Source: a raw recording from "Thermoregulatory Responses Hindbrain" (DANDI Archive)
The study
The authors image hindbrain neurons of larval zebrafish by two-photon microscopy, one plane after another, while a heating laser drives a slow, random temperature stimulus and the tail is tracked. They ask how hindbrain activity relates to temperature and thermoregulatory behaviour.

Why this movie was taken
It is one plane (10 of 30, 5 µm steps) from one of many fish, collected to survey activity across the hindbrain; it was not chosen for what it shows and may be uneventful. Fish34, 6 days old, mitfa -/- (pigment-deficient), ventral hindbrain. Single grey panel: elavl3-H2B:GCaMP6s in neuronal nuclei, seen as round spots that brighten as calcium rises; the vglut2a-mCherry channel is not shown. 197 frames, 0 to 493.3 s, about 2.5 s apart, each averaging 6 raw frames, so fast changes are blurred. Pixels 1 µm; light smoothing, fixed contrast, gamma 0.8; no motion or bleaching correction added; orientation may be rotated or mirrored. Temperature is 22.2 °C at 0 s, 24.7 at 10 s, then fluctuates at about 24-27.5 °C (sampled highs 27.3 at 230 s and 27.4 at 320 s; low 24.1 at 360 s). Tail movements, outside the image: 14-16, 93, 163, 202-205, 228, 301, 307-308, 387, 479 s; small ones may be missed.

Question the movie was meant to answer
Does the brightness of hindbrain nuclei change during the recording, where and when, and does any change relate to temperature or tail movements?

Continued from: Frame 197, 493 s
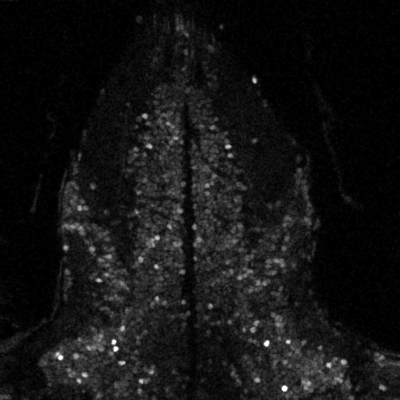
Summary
Hindbrain circuits combine sensory input, including heat relayed from the trigeminal ganglia (known from other work), and command the swims by which a larva regulates its temperature. Here nuclear GCaMP6s reports recent firing over seconds. Activity was sparse at 0 s. Every detected swim was followed by a rise in calcium, repeatedly including a dense medial group near the narrow end and usually a sparser outer row opposite. The rise was graded: largest after 14-16, 202-205, 307-308 and 479 s (about 36-42% of measured nuclei), intermediate after 163, 228 and 387 s (about 20-23%) and small after 93 s (13%) and 301 s, against 1-8% in swim-free windows. The larger waves peaked within seconds and about halved every 2.5-4 s, probably reflecting brief motor commands, tail feedback or arousal. A pair of lateral-edge neurons did the opposite: bright between swims, it dimmed after each one and recovered over seconds to about 20 s. Between swims, small groups fired separately, notably a lateral corner cluster in recurrent bursts. The larva ended quiet at 493 s. The tissue moved about 2 µm at the first and last swims and under 1 µm at the others, so displacement exaggerates some changes but not the repeated pattern.

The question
Yes for brightness and swimming; not resolved for temperature. Nuclear brightness changes in the medial columns, mid-hindbrain, broad end, lateral edge and lateral corners. Rises peak at 18, 96, 164-166, 206, 232, 302, 310, 390 and 481 s, each just after a detected movement, in overlapping sets of cells. Small groups also fire without detected swims (55, 289, 408 s). Wave size does not grow with temperature: the two largest came near 25-26 °C. The corner cluster brightened with the initial warming, but later was subdued at 26.6 °C (100-110 s), faded at 27.4 °C (320 s) and burst near 24-25 °C (367 s). Outside swims, about 2% of nuclei correlated with temperature beyond |r| = 0.4, close to chance, and slightly more matched temperatures 10-20 s in the future, so this is no evidence of heat coding. Most swims (8 of 9) fell in 10 s intervals of rising temperature, steepest at 228 and 387 s, more than chance in this plane; the five companion recordings gave mixed results, so heat-triggered swimming is suggestive only.

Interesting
1. The lateral-edge pair dims in place after every swim, more deeply after larger waves, while nuclei beside it brighten. It behaves like tonically active neurons silenced by swimming. Confident of the pattern; fairly confident it is not displacement, because it also occurs when the tissue barely moves, though a small depth change is not excluded. Test: image this pair with a calcium-independent nuclear marker and record it during fictive swimming, when nothing moves.

2. Near-mirror broad-end cells brighten on both sides after every swim and stay bright for about 10-30 s, longer than most neurons; two cells bordering the midline light late after several swims, and a near-midline cell outlasts its neighbours and also flares alone (279 s). They may carry a post-swim state such as arousal. Confident of the recurrence, unsure of its meaning. Test: faster volumetric imaging with tail tracking, then single-cell ablation or stimulation.

3. Mid-hindbrain groups on opposite sides fired in turn at 408-461 s, resembling side-alternating turning circuits known from other work (PMC4841782). Over the whole recording they were not opposed, and larger parts of the columns rose together, so independent bursts are as likely. Low confidence. Test: long recordings at constant and varied temperature, correlating left-right activity with turn direction.

